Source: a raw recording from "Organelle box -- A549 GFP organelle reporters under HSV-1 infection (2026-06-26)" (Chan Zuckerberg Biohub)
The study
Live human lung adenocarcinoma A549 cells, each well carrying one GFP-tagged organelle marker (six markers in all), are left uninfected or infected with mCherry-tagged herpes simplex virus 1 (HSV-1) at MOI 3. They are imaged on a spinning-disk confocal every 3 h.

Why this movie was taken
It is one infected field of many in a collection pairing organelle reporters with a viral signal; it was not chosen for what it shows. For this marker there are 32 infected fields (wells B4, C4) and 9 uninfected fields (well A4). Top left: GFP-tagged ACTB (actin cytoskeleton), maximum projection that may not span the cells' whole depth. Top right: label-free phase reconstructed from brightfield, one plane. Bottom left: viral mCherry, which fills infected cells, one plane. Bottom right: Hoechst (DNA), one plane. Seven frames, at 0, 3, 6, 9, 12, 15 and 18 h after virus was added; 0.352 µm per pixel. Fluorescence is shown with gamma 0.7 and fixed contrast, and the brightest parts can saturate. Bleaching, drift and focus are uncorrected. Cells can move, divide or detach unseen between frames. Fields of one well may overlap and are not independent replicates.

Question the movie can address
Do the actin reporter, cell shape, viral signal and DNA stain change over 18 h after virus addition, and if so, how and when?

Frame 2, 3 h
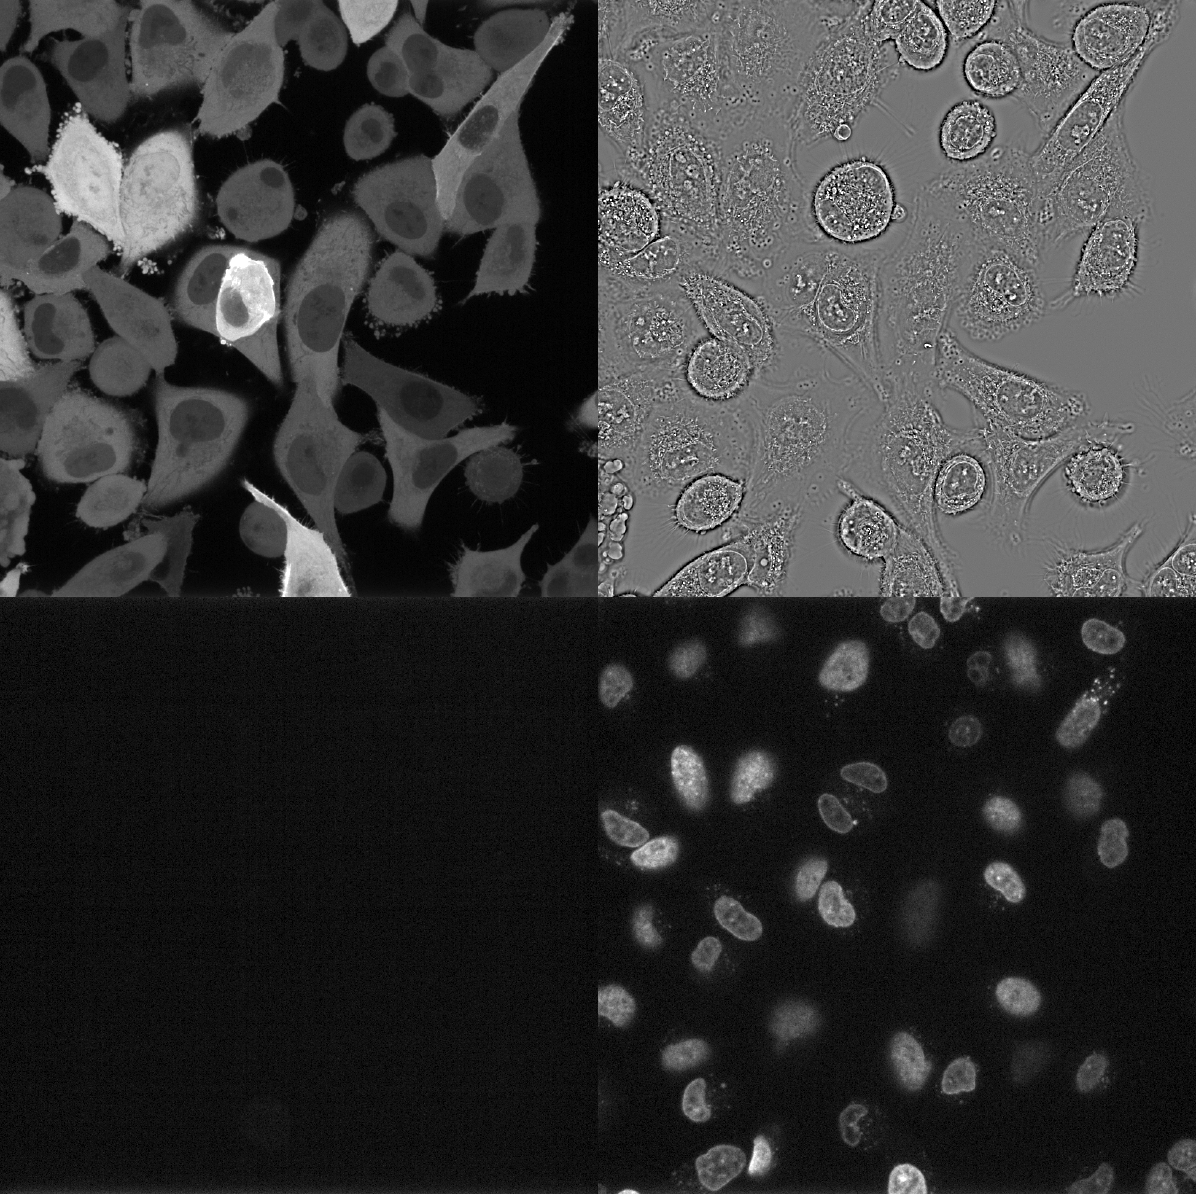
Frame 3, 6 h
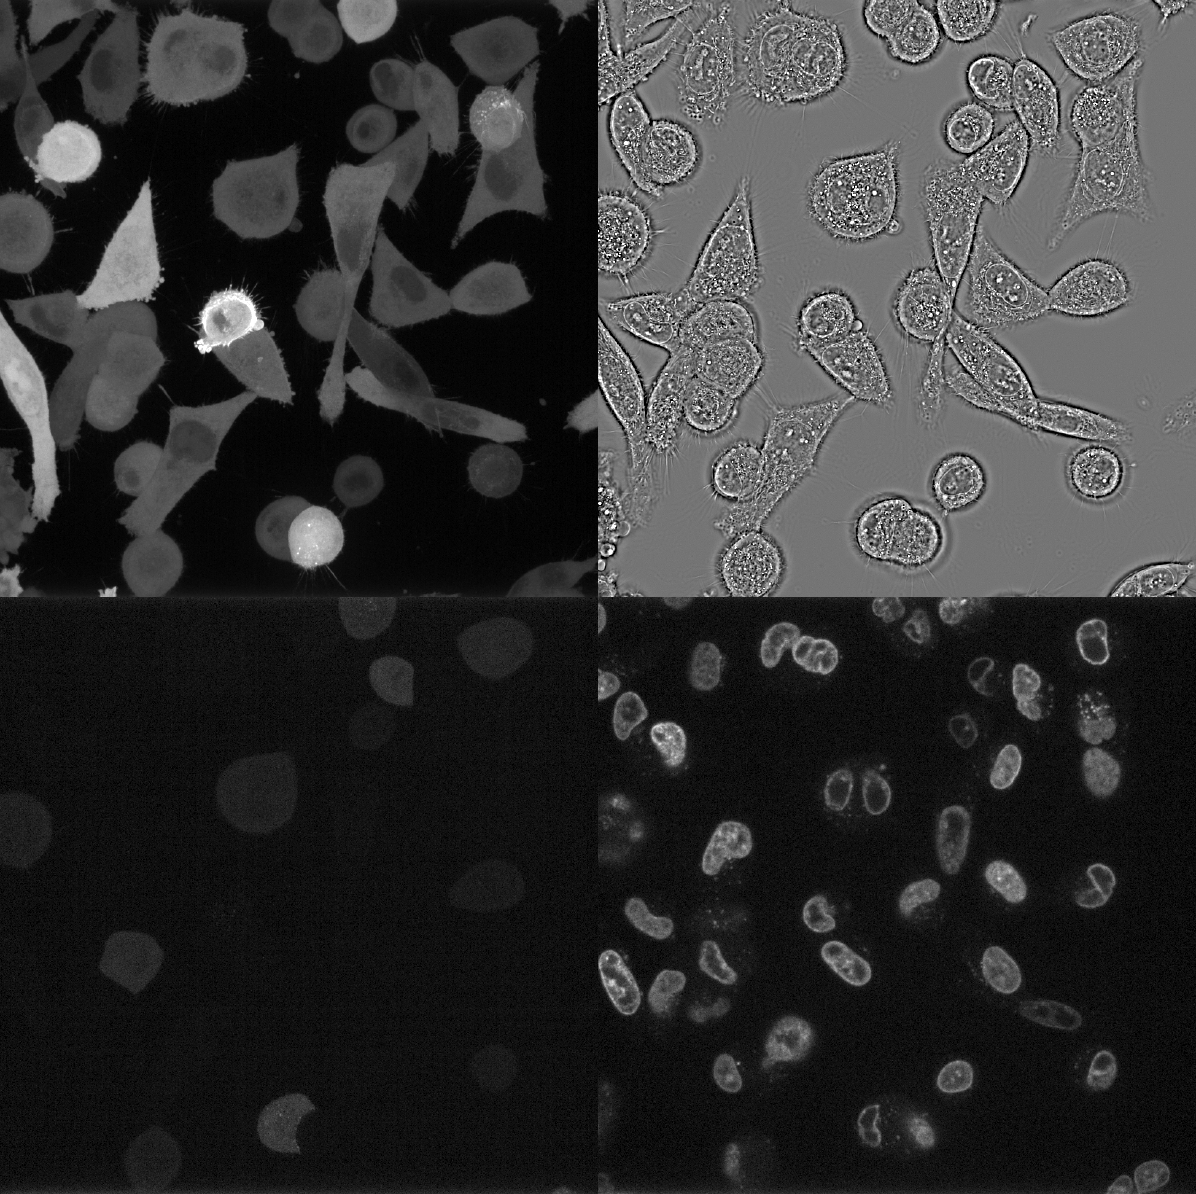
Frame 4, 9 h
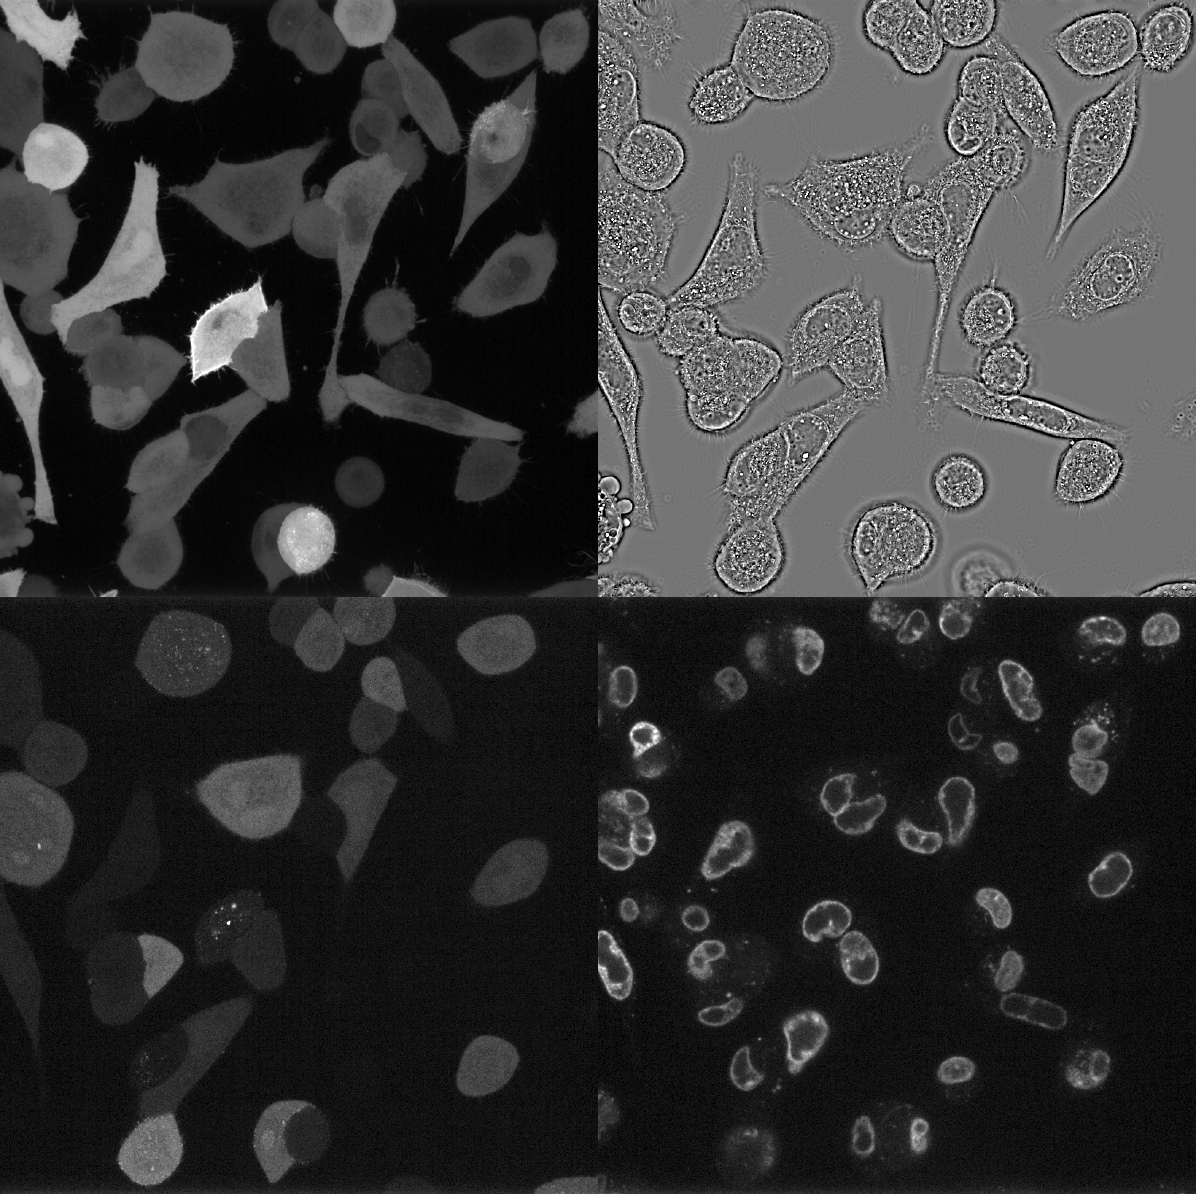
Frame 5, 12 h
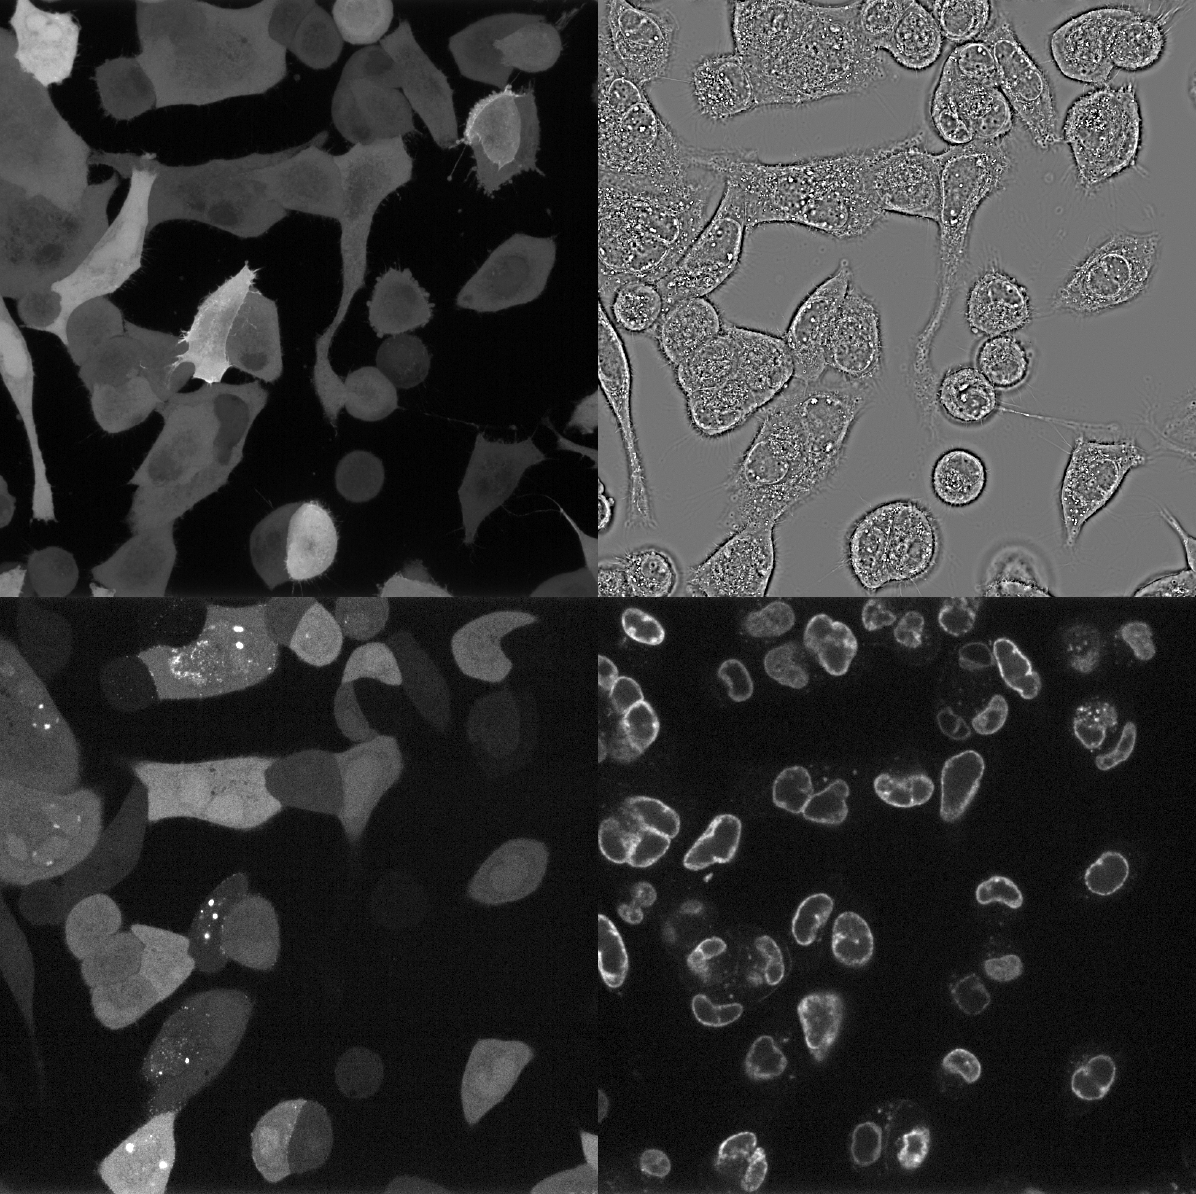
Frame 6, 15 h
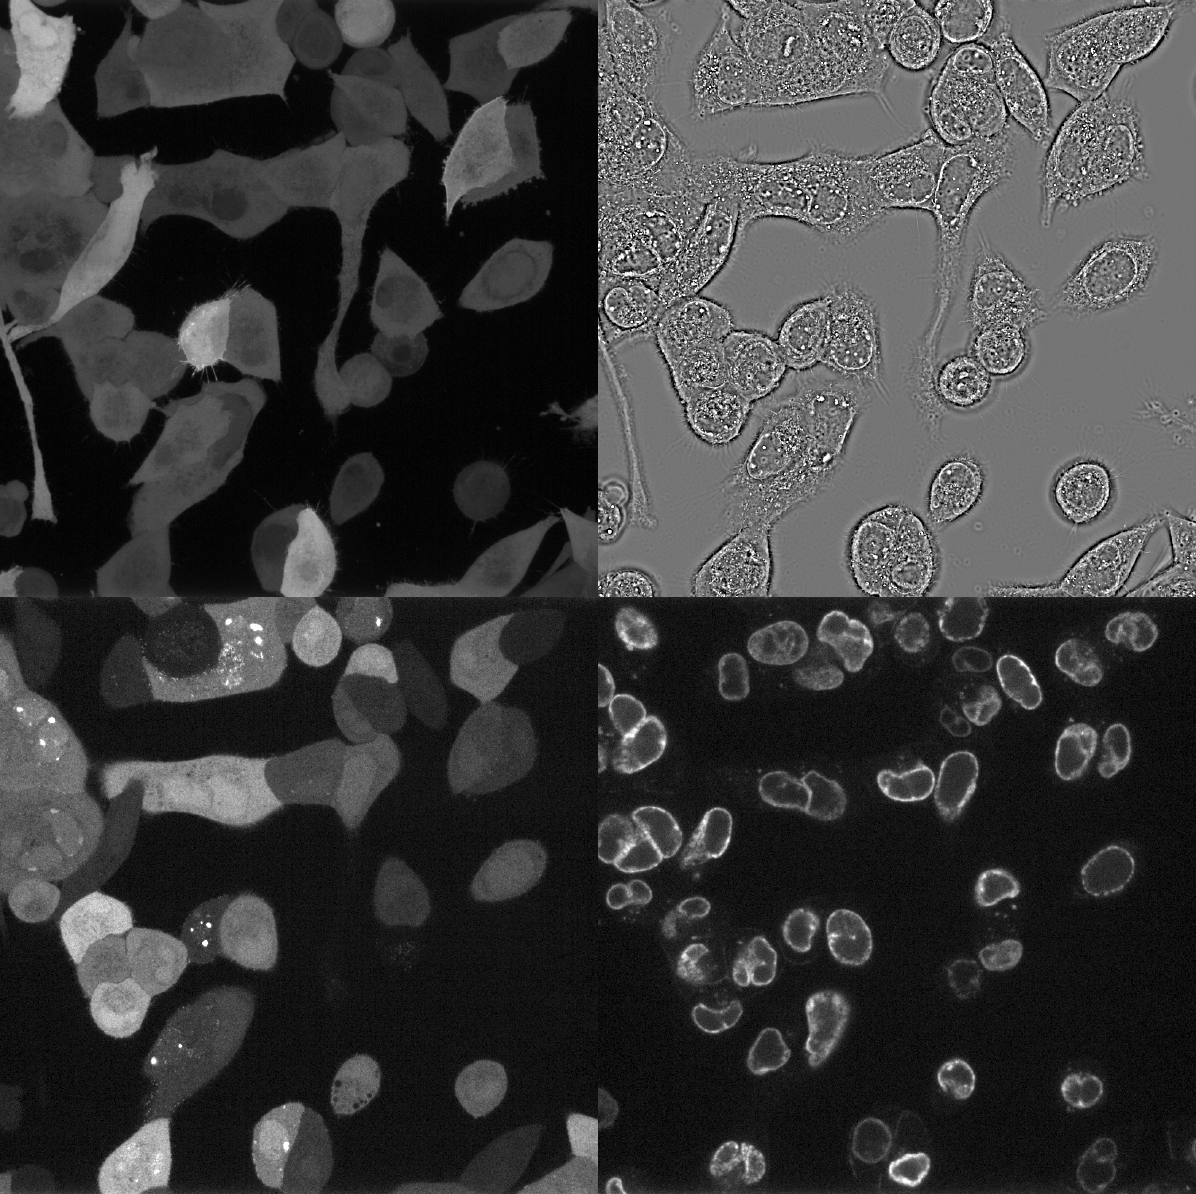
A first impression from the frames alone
Cells round before detectable viral reporter, then some re-spread while the reporter rises. Seen: many cells retract at 3 h, when mCherry is essentially absent, and cell cover reaches a minimum of about 44% at 6 h. From 9 h several strongly mCherry-positive cells flatten and rejoin neighbours, while others keep retracting. Known: HSV-1 commonly causes rounding as a cytopathic effect. Inference: an early adhesion loss, from viral entry, immediate-early expression or the inoculum, is followed by partial recovery in cells that carry on with infection. A one-way cytopathic effect does not predict this. Uninfected fields do not round, but a mock inoculum is not documented.

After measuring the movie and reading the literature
Infected cells retract early; a few spread again
In all four herpes-infected fields checked, lung cells pulled in within 3-6 hours, and one cell followed throughout became a sphere before the virus's red signal appeared and then flattened again as it rose; two uninfected fields did not retract, but no mock-treated well exists to show that the virus itself was the cause.

The controls that would name a cause, mock inoculum, inactivated virus and an expression block, are not in this dataset. What follows is about sequence, not mechanism.

Retraction is real. All four infected fields opened, from two wells, lose cover by 6 h; both uninfected fields gain it. In the main field cover falls from 76% to 43% and later regains 5-6 points. Phase texture, which does not use GFP, and a brightness-scaled threshold give the same curve, so projection or dimming is unlikely to have made it. At 3 h the fall is clear in only two of four fields; by 6 h it is clear in all. Cell loss may contribute.

Re-spreading is real in individual cells but modest and uneven. One binucleate cell was followed by its nuclear pair through all seven frames. Flat at about 1,320-1,575 µm², it was a 612 µm² sphere at 3 h with no mCherry, then 798 µm² at 6 h as mCherry became detectable and about 1,000 µm² from 9 h as it rose. This is the only cell in which area and reporter were both measured through the whole sequence. A B4_1 cell repeats it by eye. Two other main-field cells also re-spread, but the top one was already mCherry-positive when it was most rounded, and fusion or overlap is possible in both. Net cover regain is clear in two of four fields, transient in a third and absent in the fourth.

Population tracking does not strengthen this. Growth above 1.3-fold occurred in 20 of 58 infected and 2 of 9 uninfected tracks, and it was unrelated to mCherry. So I cannot say that re-spreading is infection-specific or that it belongs to cells with more virus. Nearly all cells are red by 12-18 h.

'Before the reporter' need not mean 'before infection progresses'. In the B4_1 cell, DNA was already at the nuclear rim at 6 h (rim/core 2.28 against 0.89 at 0 h), when mCherry was 1.7 grey levels above background; at 9 h it was 63. That is one cell, and Hoechst is one plane, but the ring is sharp. Across segments the link between size and rim/core is weak.

HSV-1 rounding is textbook. The nearest paper opened, PMC7948757, places it around late gene onset. PMC5215335 shows that viral pUL7-pUL51 stabilises focal adhesions, a possible but untested route to re-attachment; vaccinia is cited as rounding early and flattening late. What remains is a small new case: an infected cell that rounds, then partly re-spreads. An inoculum effect is still a live rival.

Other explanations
1. Inoculum or handling (medium change, stock factors): about 20% as main cause. For: onset by 3 h, partial recovery, undocumented mock. The control is one well and started sparser (19-22 against 35-40 nuclei). Against: cover is still minimal at 6-9 h or later and does not return to baseline; DNA margination develops in parallel. Not excluded.
2. Entry or virion components without viral expression: about 10%; not testable here.
3. Identity swap: rejected for the binucleate cell (nuclear pair seen at all 7 frames); unlikely for the B4_1 cell; possible in the automatic tracks.
4. Fusion or overlap giving apparent spreading: not needed for the binucleate cell (two nuclei at 0 h, sharp mCherry border with its neighbour at 12-18 h). Open for the top-edge and left-edge cells, where nuclei crowd together.
5. Threshold, bleaching, drift: unlikely for retraction and for the C4_9 and B4_1 regain.
6. Projection or single-plane sampling: GFP is a maximum projection, giving a widest outline, so it could not invent large cell-free gaps, and single-plane phase shows the same. It cannot measure height or volume. mCherry and Hoechst are single planes: faint reporter in a flat, out-of-plane cell could be missed, and refocusing as cells round can sharpen DNA rims. Frames 3 h apart can hide repeated rounding and spreading.
7. Mitotic rounding: unlikely; rounded infected cells examined keep interphase nuclei, unlike control mitoses.
8. Swelling enlarging projected area: may contribute to late gain (C4_9 median nuclear area 1,115 to 1,635 px from 6 to 18 h).
9. Cell loss as part of the cover fall: not excluded; see measurements against.

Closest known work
NEAREST OPENED: PMC7948757 (passages read): HSV-1 dual reporter at MOI 3 in fibroblasts; cells start to round at stage 3, when late gC appears, and are rounded at stage 4. Same: rounding staged by reporter. Differs: no re-flattening in the passages read. Left as new: single infected cells that round and then partly re-spread, in one fully measured cell.
PMC5215335 (passages read): HSV-1 pUL7-pUL51 stabilises focal adhesions; mutants round faster. Same: a viral factor opposing rounding. Differs: maintenance, not re-spreading.
PMC6249643 (passages read): HSV-1 CPE in HeLa from 8-10 h at MOI 10; discussion cites vaccinia 'cell rounding early and cell flattening late'. Same: the round-then-flatten kind, in another virus. Differs: not described for HSV-1 there.
PMC10385634 (passages read): ICP4-linked Rap1b, CDC42, RAC1 and cofilin activation with F-actin remodelling. Differs: no single-cell shape reversal.
PMC10317221: rounding separable from virus production. PMC5676043: live single-cell HSV-1 expression; nothing on re-spreading in passages read. PMC5850386: review, US3 stress-fibre breakdown. PMC13431605 was seen in search only, not opened.

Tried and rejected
MEASUREMENTS AGAINST: (a) no net regain in B4_10 (35.4, 35.6, 34.2, 31.8% from 9 h) and loss again in C4_6 (33.6 to 29.4%). (b) Track growth 20/58 infected against 2/9 uninfected, so tracking does not show re-spreading to be specific to infection; among small cells 17/31 against 0/2, but choosing small cells favours apparent growth. (c) Growth unrelated to mCherry. (d) Area against mCherry inconsistent: C4_9 rho -0.37 (p 0.033) at 6 h, +0.22 at 9 h, -0.34 at 18 h. (e) Rim/core link to size weak at 3 h and reversed later in C4_9. (f) B4_1 and B4_10 cover barely changed at 3 h (58.0 to 57.7, 59.2 to 61.3%), so retraction by 3 h is clear in only 2 of 4 fields. (g) Integrated GFP fell to 0.48, 0.59, 0.40, 0.37 of start in infected fields and rose in controls; retraction, dimming and cell loss are mixed in it. (h) Nuclear counts did not fall, but early out-of-focus nuclei may be undercounted.
REJECTED METHODS: circularity count (split cells). First montage failed, rerun. One search was refused because the quota was spent. Only 2 of the 9 control fields were opened.

